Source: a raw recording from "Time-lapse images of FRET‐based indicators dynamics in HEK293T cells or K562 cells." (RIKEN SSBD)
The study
Clustered protocadherins are cell-surface adhesion proteins involved in neuronal self-recognition. Two separately transfected populations of live human HEK293T cells were mixed and imaged 24 h later. Here one carries mouse protocadherin γB2 with the donor mTurquoise2 in EC1; the other carries a γB2 chimera (EC2-EC3 from γA3) with the acceptor Venus in EC5. Both lack the intracellular domain and have optimized linkers.

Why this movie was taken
It is one of many close-ups of single donor-acceptor contacts, collected to compare original with optimized linkers and matched with mismatched pairs; this pair is mismatched. Both panels show the same 27.6 x 7.2 µm field in one confocal plane: top, cyan, donor (405 nm excitation); bottom, yellow, Venus excited directly at 515 nm, not a FRET channel. There are 60 frames, about 1.04 s apart (0 to 61.1 s). Between frames 10 (9.4 s) and 11 (10.5 s) a 515 nm pulse targeted an undrawn 2.8 µm circle, about 62% from the left and 46% from the top of each panel. Donor brightening there would indicate FRET. Images are lightly smoothed and enlarged (0.046 µm per pixel), with separate fixed contrast and no drift or fading correction; the brightest donor pixels saturate.

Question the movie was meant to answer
Does donor signal in the targeted spot change after the Venus-bleaching pulse, and how do both channels behave there and elsewhere over the minute?

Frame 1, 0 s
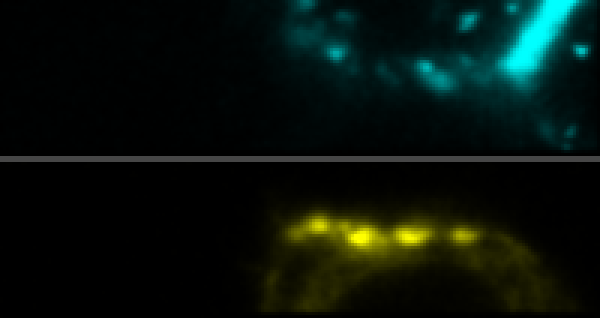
Clustered protocadherins let neurons recognise their own branches. In other work, molecules on facing membranes bind antiparallel, EC1 against EC4 and EC2 against EC3, and all these interfaces must match for stable adhesion. That arrangement would bring mTurquoise2 in EC1 of one cell close to Venus in the partner's EC5, allowing FRET. Here γB2 faces a chimera carrying γA3's EC2-EC3, so the central interface is mismatched and little trans pairing is expected. Bleaching Venus tests this: a paired donor would lose its acceptor and brighten.

Before the pulse, the Venus cell carries a row of bright chimera clusters along its border with the donor cell, above a dimmer band, probably membrane and secretory compartments, around a dark interior that may be the nucleus. The donor cell shows only weak, patchy γB2 along this border, and its spots largely fail to match the Venus clusters, so the two proteins are not clearly co-assembled. γB2 is instead concentrated in a saturated band lacking matching Venus, probably a matched γB2-γB2 contact between two donor cells. Scattered donor spots are probably vesicles. The target holds a strong Venus cluster and part of another but little donor, so any FRET change would be small. Proximity alone does not establish binding.

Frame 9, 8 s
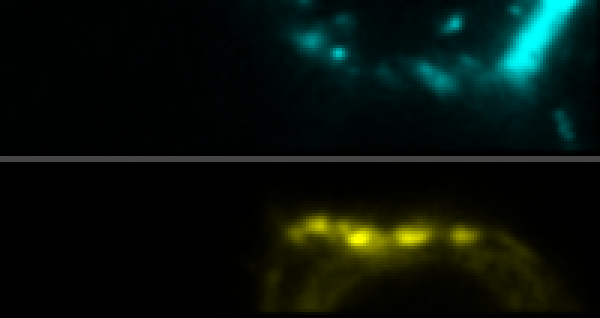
Before the pulse, the chimera clusters hold their places along the Venus cell's border, keeping their shape and dimming by only about 5-10% over 8 s, as expected of slow imaging bleaching. They probably sit in slow-moving membrane assemblies, though stability this brief does not show that γB2 is holding them from across the border. The saturated γB2 band between the presumed donor cells also stays put, as an adhesive contact would, but clipping could hide exchange or brightness changes within it.

The donor cell's small γB2 structures are far more mobile. Next to the lone border spot, diffuse γB2 gathers into a second bright spot between about 4 and 8 s, nearly doubling the local signal, as carriers coming together or rising into the focal plane would. One spot inside the cell shifts by roughly 0.6 µm, one beyond the band disappears within about 3 s, and a group near the Venus cell's flank compacts and then stretches out. This fits vesicles or tubules in transit. The upper part of the γB2 patch beside the target also dims by about a third. Donor signal therefore varies locally without bleaching, so only a prompt rise confined to the target would suggest FRET.

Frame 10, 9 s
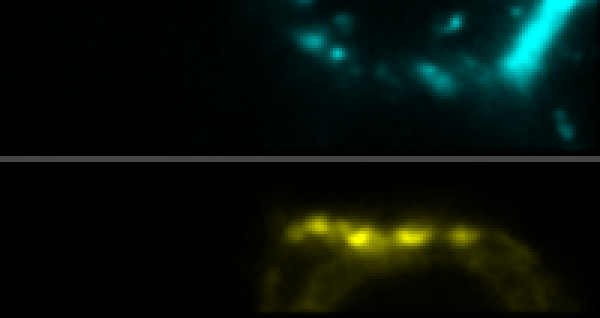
In this last frame before the pulse, the system is essentially at its baseline. The chimera clusters keep their places and approximate brightness along the Venus cell's border, and the γB2 band between the presumed donor cells stays fixed. One second is too short to tell adhesion-held clusters from slowly diffusing ones.

The small γB2 structures keep shifting subtly: the group by the Venus cell's flank gathers more signal at its far end, and the faint γB2 between the border patch and the band rearranges slightly. These changes are near frame-to-frame flicker, but would fit vesicles or tubules moving through the focal plane.

Within the target, γB2 remains faint and patchy beside the strong Venus cluster, yet its summed signal has varied by only about 2% from image to image. Venus is plentiful for bleaching. If a large share of these donors were paired, their release should stand out clearly from this flicker; only a small paired fraction would be hard to separate from it.

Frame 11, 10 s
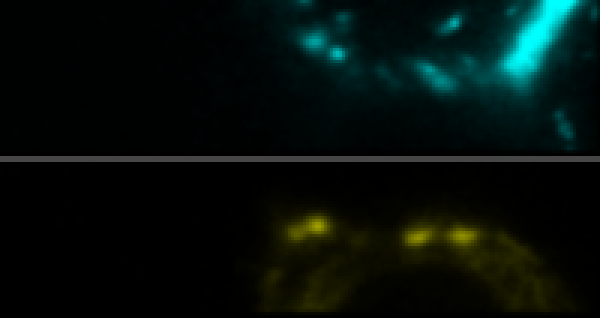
The pulse has destroyed nearly all Venus fluorescence in the target, cutting it to about one seventh, without a clear gain in γB2 donor signal. The chimera cluster there drops to a faint trace, the dim Venus around it is lost too, and the neighbouring cluster loses its target-facing side and dims. The proteins are presumably still in place with their fluorophore bleached. Bleaching also spreads beyond the target: the nearest cluster on the other side loses about a fifth, while the one farther along the border is almost unchanged.

Within the target, summed mTurquoise2 rises by only about 3%, close to its frame-to-frame flicker. The slight gain lies over the bleached cluster and the dim Venus band beneath it. Untargeted γB2 varies at least as much, as when a vesicle-like spot inside the donor cell stretches. In two matched γB2 contacts of this series, donor jumps by 25-40% in the first image after the pulse. The near absence of such a jump fits the weak pairing expected from mismatched EC2-EC3, and argues against a large paired fraction here, though a small one cannot be excluded.

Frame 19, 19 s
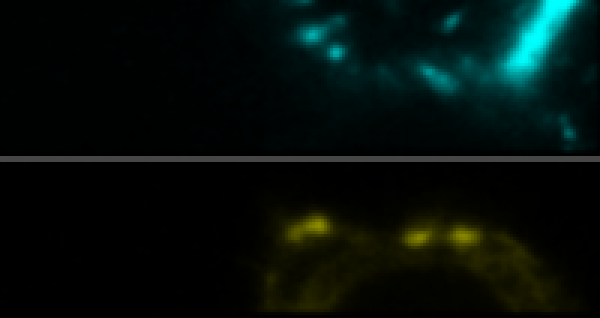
Nine seconds after the pulse, the Venus cell is refilling its dim Venus band but not its bleached cluster. Relative to unbleached parts of the band, the bleached stretch climbs from about a quarter to a third of its former level, as chimera diffusing through connected internal membranes would. The cluster stays near one seventh, and its neighbour still lacks its target-facing side. Mobile chimera is therefore close by, yet little enters these assemblies. They may be held by cis contacts, packed into an enclosed compartment or kept by some trans binding; slow exchange alone cannot say which.

Over the bleached cluster, donor signal builds by about 20% to a small peak near 14 s, then falls most of the way back by 19 s. The matched-contact FRET release is immediate and much larger. A smaller gain also lies over the dim band inside the Venus cell, where trans pairing is not expected. A side effect of bleaching is therefore likely: in other work, yellow proteins can photoconvert and cyan ones brighten under such light (PMC3072413). Shifting γB2 or a few released donors remain possible.

Elsewhere γB2 traffic continues: beyond the band a spot brightens by 14 s and fades by 18 s, and the flank structure extends and withdraws a side arm, as carriers crossing the focal plane would.

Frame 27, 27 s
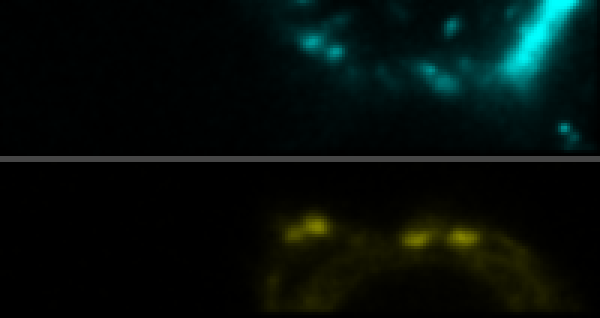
Seventeen seconds after the pulse, the Venus cell has still not refilled its bleached chimera cluster, and the neighbouring remnant keeps its place without regaining its lost side. The dim band nearby goes on recovering, to almost 40% of its former level after allowing for fading, so chimera moves within the cell but exchanges slowly into the assemblies. The unbleached clusters keep their shape and fade by roughly a tenth, probably from imaging.

The small donor excess over the bleached cluster lingers only slightly above baseline, with no further rise. Just outside the target, the border patch resolves into a small upper spot and a broader lower one, much as before the pulse, so this is probably local rearrangement rather than acceptor loss.

γB2 carriers stay active. By the Venus cell's flank, a structure extends a beaded arm toward the band by 20-22 s; the arm separates at 23 s, and a spot joins the remainder at 24 s. If this is one object, it moved about 1.5 µm in a second, plausible for motor transport, though focal-plane crossing could mimic it. Another γB2 spot, far from the target, edges inward while brightening until about 21 s, then moves back about 0.45 µm while dimming.

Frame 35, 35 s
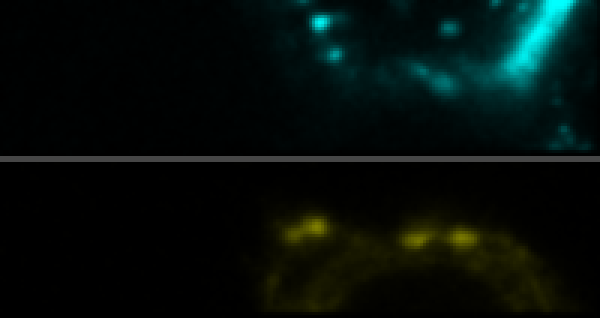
The donor cell keeps moving γB2 through small carriers, while the bleached chimera assembly still exchanges too slowly to refill. Of the paired γB2 spots farther along the border, one stays nearly still. The other dims slightly until about 31 s, then brightens and travels roughly 0.9 µm into the donor cell by 35 s, about 0.2 µm/s. This would fit a vesicle leaving the border along the cytoskeleton, perhaps an endocytic one. Its brightening lies well outside the target, so it is probably cargo merging or coming into focus, not acceptor loss.

By the Venus cell's flank, the compact γB2 spot dims as faint satellites appear, first at its base and then toward the band, suggesting tubules or small carriers spreading through the plane.

Twenty-five seconds after the pulse, the gap in the Venus row persists and its neighbour remains truncated. γB2 in the target is still faint and diffuse, with no delayed rise. The adjoining border patch's upper spot thins again, as expected of ongoing rearrangement.

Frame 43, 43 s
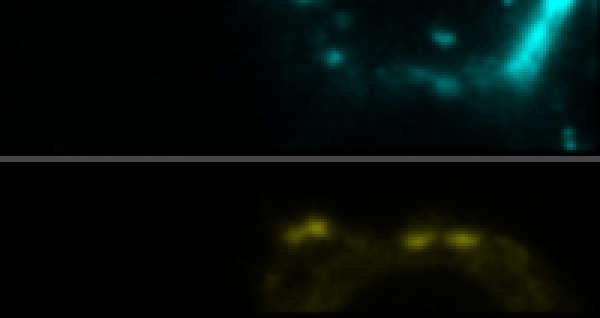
The donor cell's departing γB2 carrier speeds up, strengthening the case for active transport. After creeping at about 0.2 µm/s, it covers roughly 0.5 µm in each of two successive one-second steps, continuing deeper into the cell and reaching the field's edge by 37 s. Such a directed run is probably motor-driven, though which motor and what compartment remain unknown. Its former neighbour stays put, so the whole cell is not shifting.

A separate internal γB2 spot drifts about 0.5 µm toward the border, mostly after 39 s, and elongates, perhaps as a vesicle deforms or two come together. By the Venus cell's flank, the scattered satellites give way to one two-lobed structure.

Thirty-three seconds after the pulse, the bleached chimera assembly remains unfilled and its truncated neighbour only fades along with the untouched clusters. The dim band beneath them has meanwhile regained almost half of its former level relative to unbleached regions, so the cluster is not empty for want of mobile chimera nearby. The border patch's upper γB2 spot blurs into a faint streak reaching the target's edge; this late, diffuse shift looks like redistribution, not FRET release.

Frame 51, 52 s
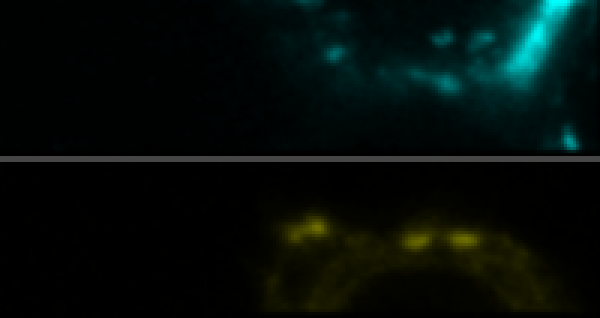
The donor cell splits one of its internal γB2 structures. The spot that had elongated by 43 s stretches again at 45 s, compacts at 47 s, then resolves into two at 48 s. One part stays put and dims, while the other moves toward the saturated band, widening the gap from about 1 µm to 1.8 µm by 52 s, roughly 0.2 µm/s. This would fit a carrier budding from an endosome-like compartment, with the parent losing cargo, although two overlapping vesicles parting would look similar.

By the Venus cell's flank, the two-lobed γB2 structure extends a faint arm toward the band at 47 s. A spot stands apart at 48 s and then fades, much like the earlier arm, and the remainder compacts and brightens by 52 s.

Nearly 42 s after the pulse, the chimera gap and its truncated neighbour are unchanged, so the clusters still exchange little. γB2 in the target remains faint with no delayed rise, leaving no evidence of FRET.

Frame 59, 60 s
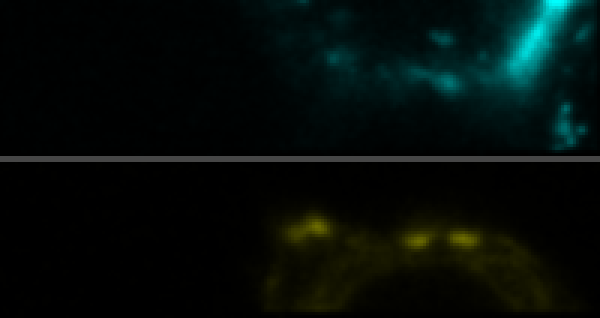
The donor cell carries the newly separated γB2 carrier to the saturated contact band. It covers about 1.1-1.4 µm in 5 s, roughly 0.25 µm/s, touching the band by about 55 s, overlapping its edge at 56-57 s and no longer visible by 58 s. This could be cargo delivered to the contact, but fusion is not resolved: the bright band could hide a docked vesicle, or it may have left the plane.

By the Venus cell's flank, γB2 now seems to move the other way from the earlier arms. A spot appears about 1.9 µm from the compact structure at 56 s, an arm links the two at 57 s, and the whole breaks into several beads by 60 s, as a carrier joining a reshaping tubulo-vesicular compartment might. The lone border spot also fades and spreads.

Fifty seconds after the pulse, the chimera gap remains and γB2 in the target shows no late rise. With nothing like the 25-40% jump of matched contacts, the movie gives no clear evidence of FRET, though the scarce donor here leaves weak pairing untested.

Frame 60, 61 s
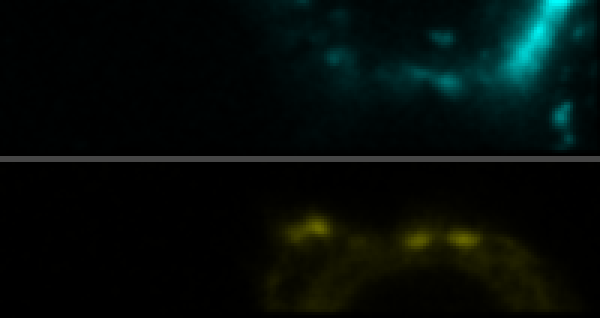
The donor cell's γB2 compartment by the Venus cell's flank condenses again within the last second. Its upper beads draw together into one compact, tapered body, the side bead disappears, and a smaller lower bead now stands apart. A tubulo-vesicular compartment pulling in or merging its parts would do this, though beads slipping out of the focal plane could look the same. Beyond the band, a small γB2 spot also dims, while the border patch and band hold their places.

At the contact, nothing clearly changes. Fifty-one seconds after the pulse, the chimera gap is still unfilled and its neighbour still truncated, although the dim band beneath has recovered to nearly half its former level once fading is allowed for. γB2 in the target is still faint, with no rise beyond flicker in this last second. The mismatched pair thus ends with clusters that exchange far more slowly than the surrounding chimera, and without the strong donor release seen at matched contacts. That fits weak trans pairing but cannot rule out a small paired fraction.

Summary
Clustered protocadherins pair through matching EC1-EC4 domains, which should bring mTurquoise2 on γB2 near a partner's Venus; in other work this trans binding is strictly homophilic (PMC8901172). Here the chimera carries γA3's EC2-EC3, so stable pairing is unlikely. From 0 to 9 s, the Venus cell keeps a row of chimera clusters along its border. The donor cell has little γB2 there and concentrates it in a saturated band, probably a γB2-γB2 contact between donor cells.

At 10 s, the pulse removes most Venus from the targeted cluster and one side of its neighbour. Neither recovers by 61 s, whereas the dim band beneath them regains nearly half its former level once fading is allowed for. Chimera is therefore mobile in the cell but exchanges slowly into the clusters.

The donor cell meanwhile moves γB2 in probable vesicles and tubules. One leaves the border after 31 s, an internal structure separates at 48 s, and one part reaches the band by about 55 s. The compartment by the Venus cell's flank repeatedly extends, fragments and condenses. From the pulse to 61 s the surviving chimera clusters lose about a third or more of their signal, and total donor falls by about a fifth, probably through imaging bleaching, though focus and γB2 leaving the plane may contribute.

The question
Largely answered. Between 9 and 10 s, Venus in the target falls to about one seventh, but summed donor there rises only about 4% over the next five images, while donor elsewhere falls about 2%. Two matched γB2 contacts in the series jump by 25-40% at once; three other contacts of this mismatched pair change by about -3 to +3%. The slight gain lies over the bleached cluster, where donor builds by about 20% until 14 s and is back to baseline by 35 s, and over the internal Venus band, where trans pairing is not expected. That pattern suggests a bleaching side effect such as photoconversion (PMC3072413), though redistribution or a few released donors cannot be excluded. A weak late streak entering from the border patch looks like redistribution. Clusters outside survive and fade; donor elsewhere moves, brightens and fades locally, and the band steadily loses saturation. The movie thus shows effective acceptor bleaching and no matched-size FRET release, as mismatch predicts. Scarce donor in the target leaves weak pairing untested.

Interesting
1. The chimera clusters stay unfilled for 51 s without clear co-assembly with γB2, although the dim band beside them refills. Cis contacts or an enclosed compartment could retain them; the missing intracellular domain makes direct cytoplasmic anchoring unlikely. The contrast in exchange is clear, its cause uncertain. Bleaching clusters in isolated cells, with cis-interface mutants and surface labelling, would test this.

2. γB2 lacking its intracellular domain still travels in carriers, at about 0.2-0.3 µm/s and near 0.5 µm/s in one run from the border. In γA3, a cytoplasmic motif directs endolysosomal trafficking (PMC4660814), so some transport here evidently proceeds without that domain. Movement is convincing; compartment identity and delivery to the band are not. Nocodazole, endosomal markers and fast volume imaging would help.

3. γB2 is abundant in the presumed donor-donor band but sparse opposite the chimera. Matching may draw γB2 into one contact and deplete the other; γB4 without its intracellular domain forms ordered arrays at cell contacts (PMC11830823). Confidence is low, because prior contact or expression could explain it. Comparing matched and mismatched neighbours with a membrane marker, and removing calcium to disrupt adhesion, would test it.

